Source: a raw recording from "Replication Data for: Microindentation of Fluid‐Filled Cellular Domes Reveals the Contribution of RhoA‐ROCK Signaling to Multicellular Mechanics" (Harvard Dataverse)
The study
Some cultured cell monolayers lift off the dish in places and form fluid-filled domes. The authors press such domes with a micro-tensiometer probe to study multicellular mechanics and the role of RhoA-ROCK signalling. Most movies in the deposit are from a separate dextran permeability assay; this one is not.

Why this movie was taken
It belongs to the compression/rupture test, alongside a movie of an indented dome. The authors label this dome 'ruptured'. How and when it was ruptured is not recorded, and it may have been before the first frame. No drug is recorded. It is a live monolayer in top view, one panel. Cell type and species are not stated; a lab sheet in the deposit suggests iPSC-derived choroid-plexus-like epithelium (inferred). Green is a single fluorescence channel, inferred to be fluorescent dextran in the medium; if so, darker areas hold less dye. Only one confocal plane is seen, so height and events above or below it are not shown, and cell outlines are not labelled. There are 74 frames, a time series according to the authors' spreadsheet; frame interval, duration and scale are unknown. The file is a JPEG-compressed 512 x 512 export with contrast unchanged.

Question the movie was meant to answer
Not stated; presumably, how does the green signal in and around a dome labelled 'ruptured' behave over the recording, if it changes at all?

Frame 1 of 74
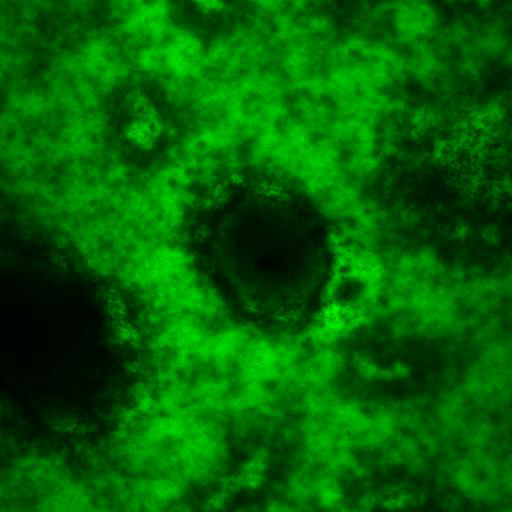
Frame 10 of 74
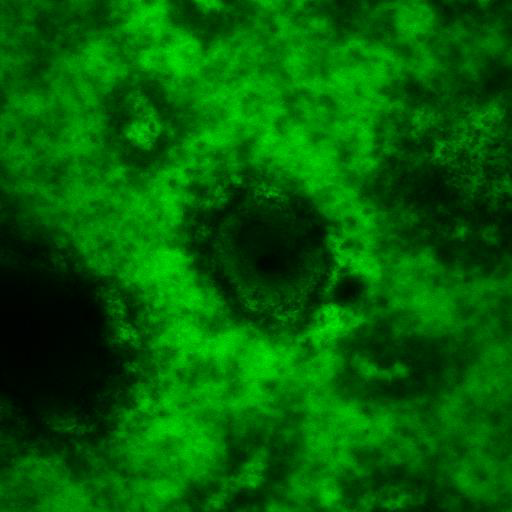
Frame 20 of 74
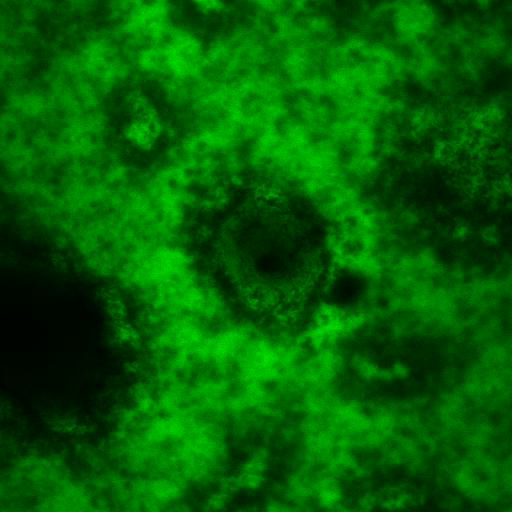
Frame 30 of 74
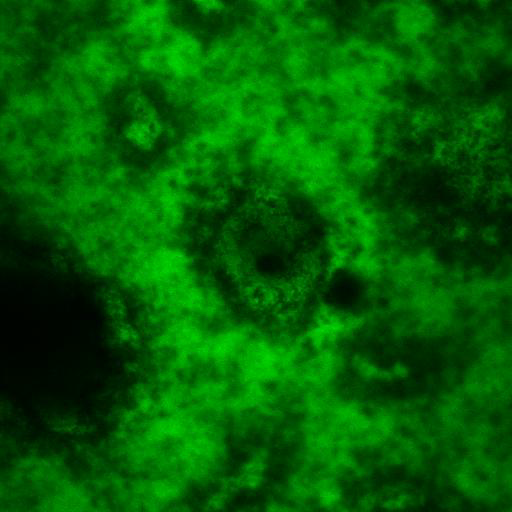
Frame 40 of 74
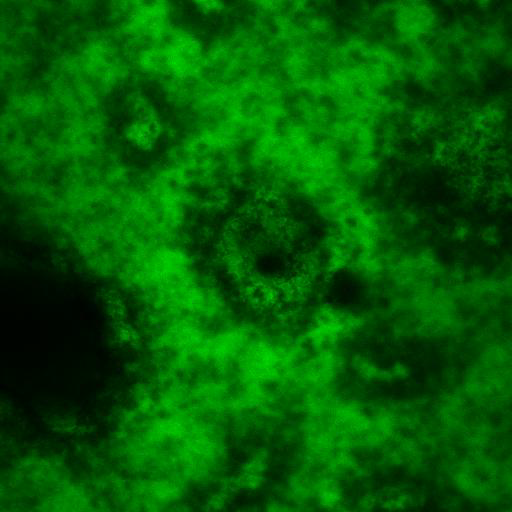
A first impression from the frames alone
The flank pocket behaves like a transient outlet: it darkens quickly, recovers slowly, and leaves a dim band that outlasts it. Seen: the pocket is already partly dark at frame 1, darkens sharply over the next few frames, widens to about frame 30, then regains signal and blurs, while a dim band beyond it persists to frame 74. The underlying tissue pattern stays recognisable. Established: a pressurised lumen with a breached wall should discharge fast and then decay. Inference: if the signal is dextran, the band maps dye-poor luminal fluid spreading close over the sheet, perhaps because it is denser than the medium. An alternative not pursued in the notes is fluid driven under the sheet, forming a shallow secondary detachment. Because the pocket is present at frame 1, recording probably began near or after the start of the leak.

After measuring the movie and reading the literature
A burst cell dome seems to spill a plume
As one fluid-filled blister of cultured cells labelled 'ruptured' sinks, a dark spot grows and fades at its side and a dim plume spreads away over the neighbouring cells, which is best explained, though not proven, by dye-poor fluid draining through one hole.

What cannot be tested comes first: there is one ruptured dome, one plane, no time or length scale, no tracer in the lumen, and the only comparable movie is saturated. No hole is seen directly.

Some cultured epithelia pump fluid beneath themselves and lift off as pressurised domes. The authors label this one ruptured. The first reader took a dark flank pocket for the outlet and a dim band beyond it for spilled fluid. The observation is confirmed; the interpretation is the best available, in part.

The dome sinks during the recording: its interior signal rises 4.3-fold and its texture moves inward, quickest at first. A single flank spot darkens steeply (tau 2.6 frames), bottoms near frames 24-29 at 0.31 of its first value, about as dark as the lumen, and recovers to 0.78.

The band is more than a stain that lingers. Its edge arrives later farther out, in order at 13 of 13 columns, and one faint head slows as it goes while tissue behind it recovers. It lies in 2 of 18 sectors and forms the only large dim patch in the field. Beside the pocket it is still deepening at the end.

Above or below the sheet? Mid and far tissue texture is kept as well as in control tissue. Over frames 37-39 the plume shifts sideways along its whole length, in 5 of 5 and then 4 of 5 blocks, while tissue moves at most 0.02 px per step; control regions never do this in 73 steps. So most of the band seems to lie in free liquid. Beside the pocket texture is lost (0.49) and local lifting remains possible. A drifting strand or probe could also shift as one and is the main rival.

Several results go against the simplest story. The pocket's depth followed the dome's filling rate in raw form (r 0.96 from frame 30), but this vanishes when trends are removed. The filling rate is nearly constant over frames 2-12 while the pocket darkens sharply, so a fast-then-decaying discharge is not shown by that measure. Nor is dimming purely proportional, as plain dilution would give.

A faint streak fading in frames 1-4 hints that the leak began or changed heading near the start; this is inference.

That a breached pressurised lumen should discharge is expected, and burst release is described in a review. The nearest opened study of domes shows resealing without leak. Images of the outflow were not found, but the source paper could not be opened, so novelty is modest and unproven.

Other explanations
1. Probe, floating fragment or strand excluding or shading dye, about 10%. For: the head is one compact blurred patch; the plume moves sideways together in one episode. Against: nothing solid is resolved, the dimming fills outward progressively, and the pocket grows and fades during collapse.
2. Fluid driven under the sheet (secondary detachment) as cause of the whole band, about 7%. For: texture beside the pocket is lost (correlation 0.49) and dimming there is not a simple scaling (slope 0.32). Against: mid and far texture kept; the head passes and tissue recovers; sideways shift over immobile tissue. Beside the pocket it is not excluded.
3. The folding flank or a bulge crossing the focal plane, about 5%. It may shape the pocket (texture above the pocket also changes, 0.36) but does not give a front 150 px away.
4. Bleaching, focus, drift, compression, single-plane sampling: not sufficient. Drift is sub-pixel, the change is confined to 1 patch, and 400 remote ROIs do not show it. No projection or averaging is recorded for the movie. JPEG blocks can coarsen edges but cannot make an ordered front. A single plane does hide height, so any lifting or sinking through the plane can masquerade as intensity change.

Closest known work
Nearest opened: PMC6934680 (passages). MDCK domes and other epithelial lumens hold about 100-300 Pa; domes reseal after pipette entry and injected FITC-dextran stays in for 5 min; what makes domes collapse is called unknown. Same: fluid-filled domes, dye used to look for leak. Differs: no leak, no outflow. Left as new: an apparent outflow imaged from one collapsing dome.
PMC13571819 (review, passages): lumen rupture when tension exceeds adhesion, and burst-heal release of fluid and pressure. Same idea, general; no plume in the passages read.
PMC10690596 (passages): AFM of domes, slow shrinking and drug-induced contraction; no match for rupture, collapse or leak.
PMC5020616, PMC8779378, PMC12238380: seen in search results only, not opened.

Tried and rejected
Pocket depth as a read-out of leak rate: dropped, because the correlation from f30 does not survive detrending (-0.43, -0.06) and frame-to-frame changes of smoothed rate and pocket correlate only 0.39 (f10+) and -0.09 (f30+). Raw frame differences of dome and pocket correlate -0.61 (f10+) and -0.26 (f30+), which fits the reading but is still trend-affected. Front power law (exponent 0.59): start time is fitted and some head positions jump between minima, so descriptive only; the tracker also loses the head after f47. Dark-ring radius was unusable. Pocket texture shift was not trusted (correlation 0.24). Missing time at f37-38 is not supported, since dome brightening is ordinary there. The indentation movie fails as a control through saturation. Ten searches found no outflow plume from a ruptured dome.

